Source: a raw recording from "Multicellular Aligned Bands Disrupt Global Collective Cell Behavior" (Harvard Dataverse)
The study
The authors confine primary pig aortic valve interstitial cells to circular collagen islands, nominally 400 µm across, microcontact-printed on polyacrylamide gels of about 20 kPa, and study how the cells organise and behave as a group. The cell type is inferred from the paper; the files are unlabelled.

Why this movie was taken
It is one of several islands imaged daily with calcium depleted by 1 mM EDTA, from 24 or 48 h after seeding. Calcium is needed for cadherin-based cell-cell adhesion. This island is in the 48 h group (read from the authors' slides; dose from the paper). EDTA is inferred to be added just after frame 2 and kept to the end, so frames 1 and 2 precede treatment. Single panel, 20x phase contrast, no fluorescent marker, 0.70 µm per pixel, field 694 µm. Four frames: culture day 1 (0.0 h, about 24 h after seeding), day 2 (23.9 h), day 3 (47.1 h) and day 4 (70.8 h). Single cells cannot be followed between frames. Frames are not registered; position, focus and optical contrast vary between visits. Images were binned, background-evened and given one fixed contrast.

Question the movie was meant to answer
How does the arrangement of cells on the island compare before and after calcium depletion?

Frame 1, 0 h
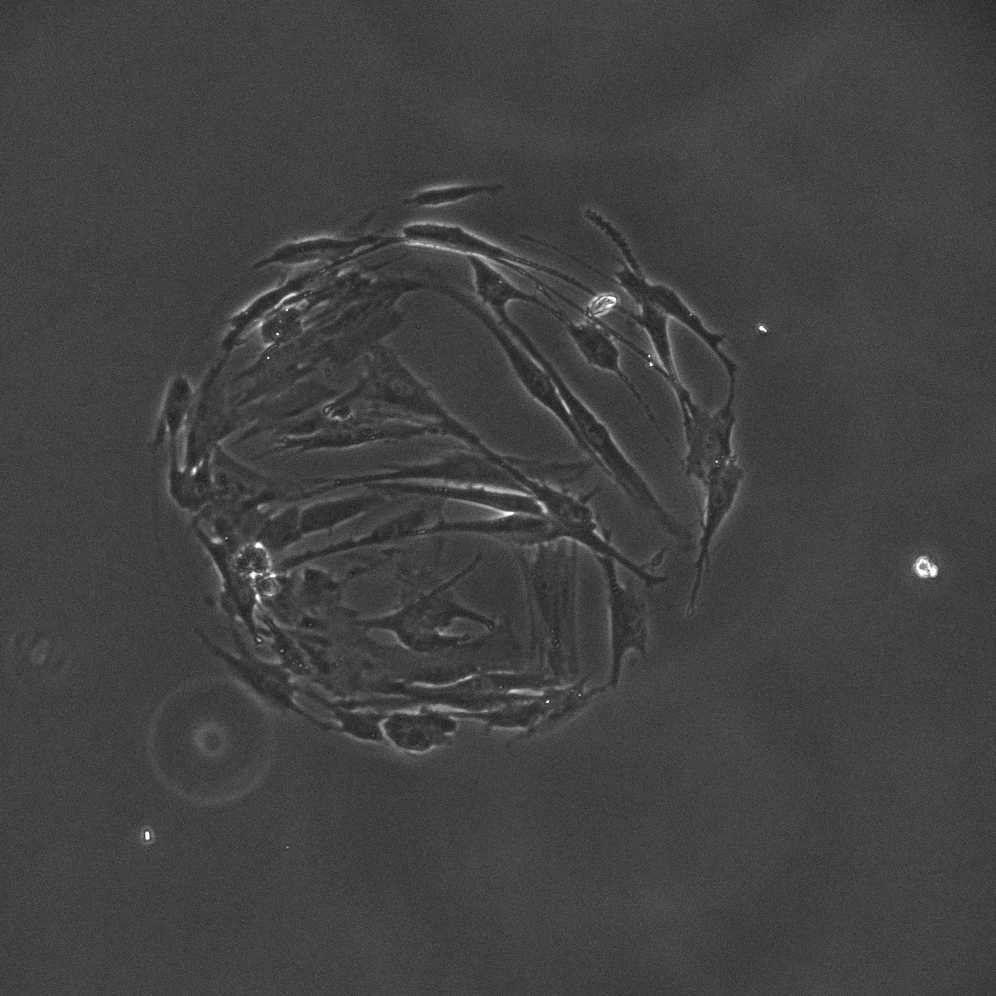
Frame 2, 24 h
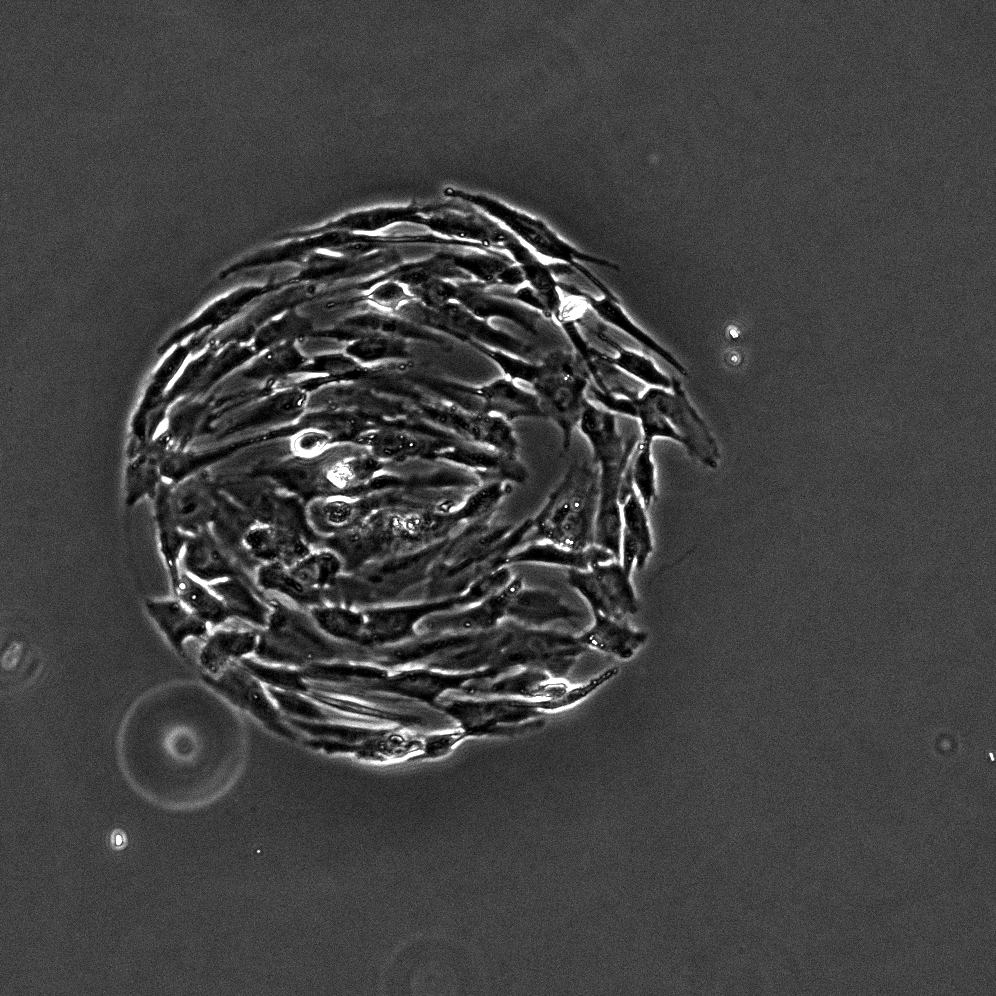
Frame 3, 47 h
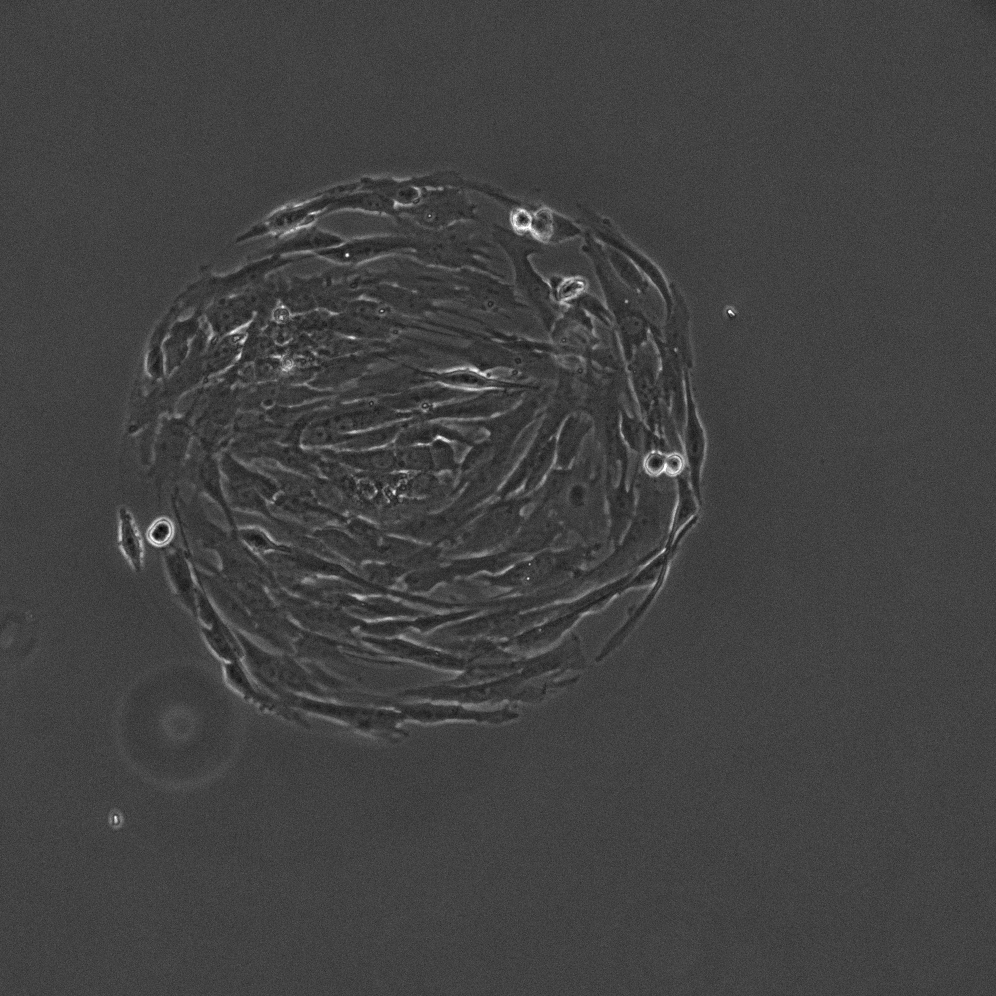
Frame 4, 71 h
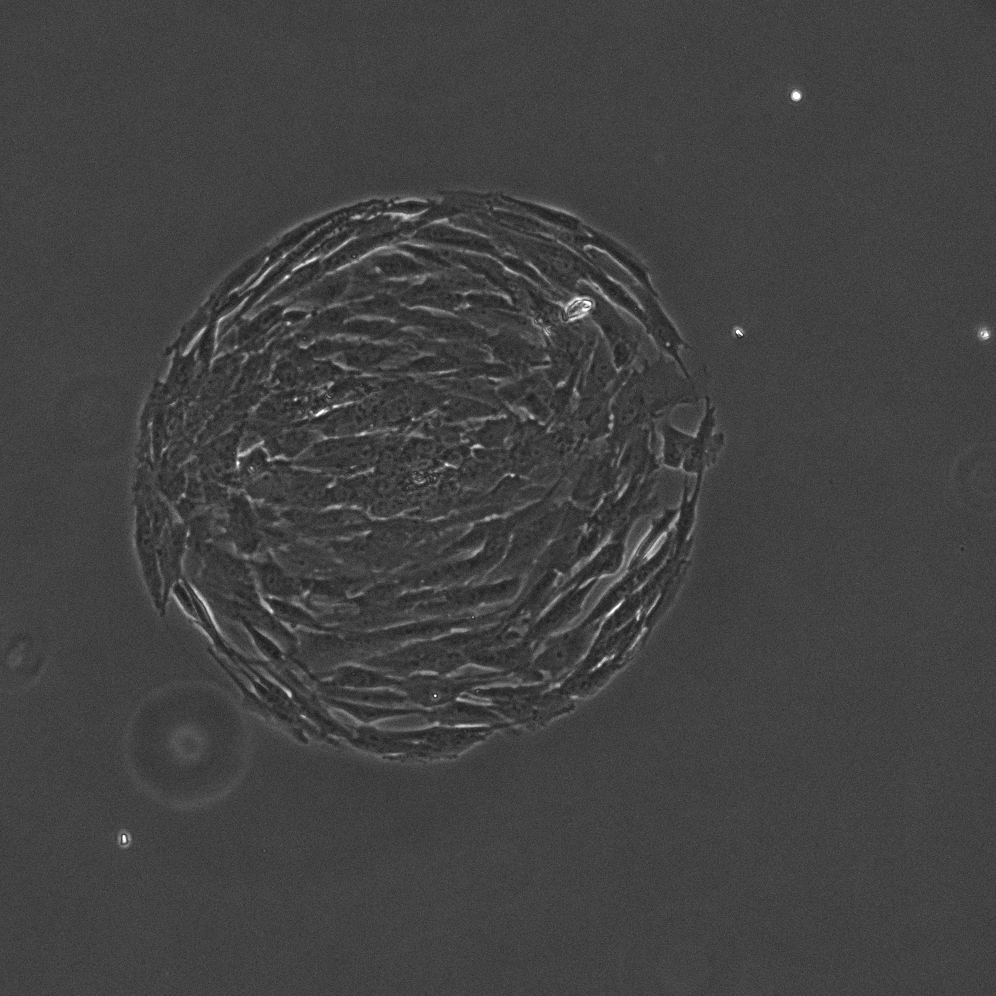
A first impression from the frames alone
The sheet's weak margins lie at the two poles of its own alignment axis. Seen: the clearest margin failures lie near the ends of the interior axis. The right rim is bare at 24 h. At 47 h a spindle and a round cell sit apart at the left margin. At 71 h the right rim holds openings spanned by thin processes. The top and bottom, where rim and interior cells run parallel, stay better covered, although they also had gaps at 47 h. Inference: aligned contractile cells pull mainly along their long axis. At the poles they meet the rim cells nearly at right angles, so they would pull the rim inward and separate it from the disc edge. The earlier notes suggested patchy collagen or local tension at the right rim; this links both flanks to the nematic pattern and needs no EDTA effect. The 24 h retraction precedes treatment.

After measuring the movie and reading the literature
Edge gaps show no link to alignment axis
On small round islands of heart-valve cells, bare notches in the outer edge looked as if they sat at the two ends of the direction the cells point in, but the notches leaned that way in only 11 of 21 images and clearly on only 2 of 6 islands, which is what chance would give.

First, what could not be tested: no force, myosin or collagen was recorded and no untreated island could be opened. The test that could be run, gap angle against each island's own axis, came out against the finding.

Valve interstitial cells on a round island form a ring of spindles along the edge around an aligned interior. The first reader proposed that the sheet fails where the interior axis meets the ring, because aligned cells pull it inward.

The named gaps exist. The lower right rim is recessed by 10-12% of the radius at 24 h, a spindle and a round cell stand apart on the left at 47 h, and openings lie in the right rim at 71 h. But a full turn of the edge finds 63% of the outer notch within 30 degrees of the axis at 24 h (chance 33%), then 21% and 23%.

Over six islands, notches lean towards the poles in 11 of 21 frames. Two islands, both EDTA24h, lean polar; four, all EDTA48h, score about zero or negative. Random rotation of the axes gives p = 0.41, or 0.38 without this movie, and the result survives changes of axis window, disc fit and segmentation. Notches do not follow local cell angle either. Added polar notches of 2-3% of the radius in every frame would have been found in 81-99% of trials; notches present in half the frames in only 32-59%. So a standing weakness is unlikely, and an occasional one remains open.

Two results go against my reading. The EDTA24h pair together gives p = 0.08, a grouping chosen afterwards and already visible before EDTA. Openings just inside the rim lean polar (p = 0.02), as wedge-shaped packing voids would without any pull; this weakens to p = 0.07 without this movie, and to 0.07-0.09 or nothing on re-segmentation.

Notches recur between days on two islands and in one pair on a third, which suits a fixed local cause there; on this island they mostly do not.

Binning, background evening and fixed contrast cannot move a notch round the rim, but thin cells may be missed, and four daily frames invite choosing different gaps on different days.

The record does not mention margin gaps; the paper could not be opened. The nearest opened work describes two defects in discs of spindle cells; hole formation near defects is known in epithelial models. Nothing new is established: real gaps, no demonstrated link to the axis.

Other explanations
1. Axial contraction pulls the rim in at the poles (the reader's interpretation; about 8%). For: the 24 h frame; EDTA24h ROI11 and ROI13. Against: 4 of 6 islands score about zero or negative; no pooled effect. Force, myosin and monolayer stress were not measured and cannot be here.
2. Packing voids: interior cells meet the tangential rim at an angle and leave wedge-shaped holes without any pull (about 20% for inner openings). For: openings polar, 0.20, p = 0.02; local radiality at 0.70-0.85 R p = 0.009, held-out p = 0.047. Against: p = 0.07 without the main movie; at 0.55-0.75 R p = 0.07, held-out 0.24; re-segmented p = 0.07-0.09, held-out 0.20-0.31, and negative (-0.04, -0.06; held-out about -0.15) at the lowest threshold; several measures tried; radiality band overlaps the gaps.
3. Missing or patchy collagen or another fixed local cause (about 30% on some islands). For: notches recur at the same angles between days in A2_ROI18 (0.47, 0.85; also beside a bridge to a neighbour, that sector masked), B1_ROI9 (0.64, 0.58) and the last pair of A1_ROI13 (0.72). Against: no clear recurrence in main (0.07, -0.01, 0.41, the last p = 0.21), A2_ROI12 or A1_ROI11. No collagen stain.
4. Measurement artefact. Thin low-contrast cells can be missed, and inner openings do depend on the threshold. The outer result does not depend on centre, radius, axis window or threshold, and the large notches are visible by eye.
Percentages are judgements; rivals are not exclusive.

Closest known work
Nearest opened: PMC8767198 (passages), which cites Duclos et al. for two reproducible defects when spindle cells grow in a small disc and calculates their positions with tangential boundary alignment. Same: geometry and two-pole layout. Differs: no rim gaps. What is left as new: nothing established; only the untested idea that openings inside the rim favour the poles.
PMC13469578 (passages): model, and cited MDCK experiments, where holes form near nematic defects. Differs: epithelium, interior holes, holes suppressed at high friction.
PMC10372565 (passages): fibroblasts denser at imposed +1 and sparser at -1 defects. Differs: ridged substrate, integer defects, crowding at positive defects.
PMC10019763 (passages): myoblasts accumulate at the head of stationary +1/2 defects and form bilayers. Differs: accumulation, no margin.
PMC10334361, the source: could not be opened.

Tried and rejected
First circle fits failed on sparse islands; replaced by one radius per island with a quantile fit. Tested: outer deficit, total uncovered annulus (p = 0.22), enclosed openings; global axis and local radiality at two depths; pre-EDTA (outer deficit 0.053, p = 0.28) and later frames (-0.005, p = 0.54); aligned frames only (0.072, p = 0.31). Unnormalised notch depth, pole minus mean: +0.09% R, p = 0.36. 48 h islands alone: -0.08, p = 0.73; 24 h islands alone: 0.23, p = 0.08. The nominal p = 0.02 for enclosed openings was not accepted: it includes the discovery island, is one of several measures and does not survive re-segmentation. Not possible here: untreated islands, traction, myosin inhibition, collagen stain.

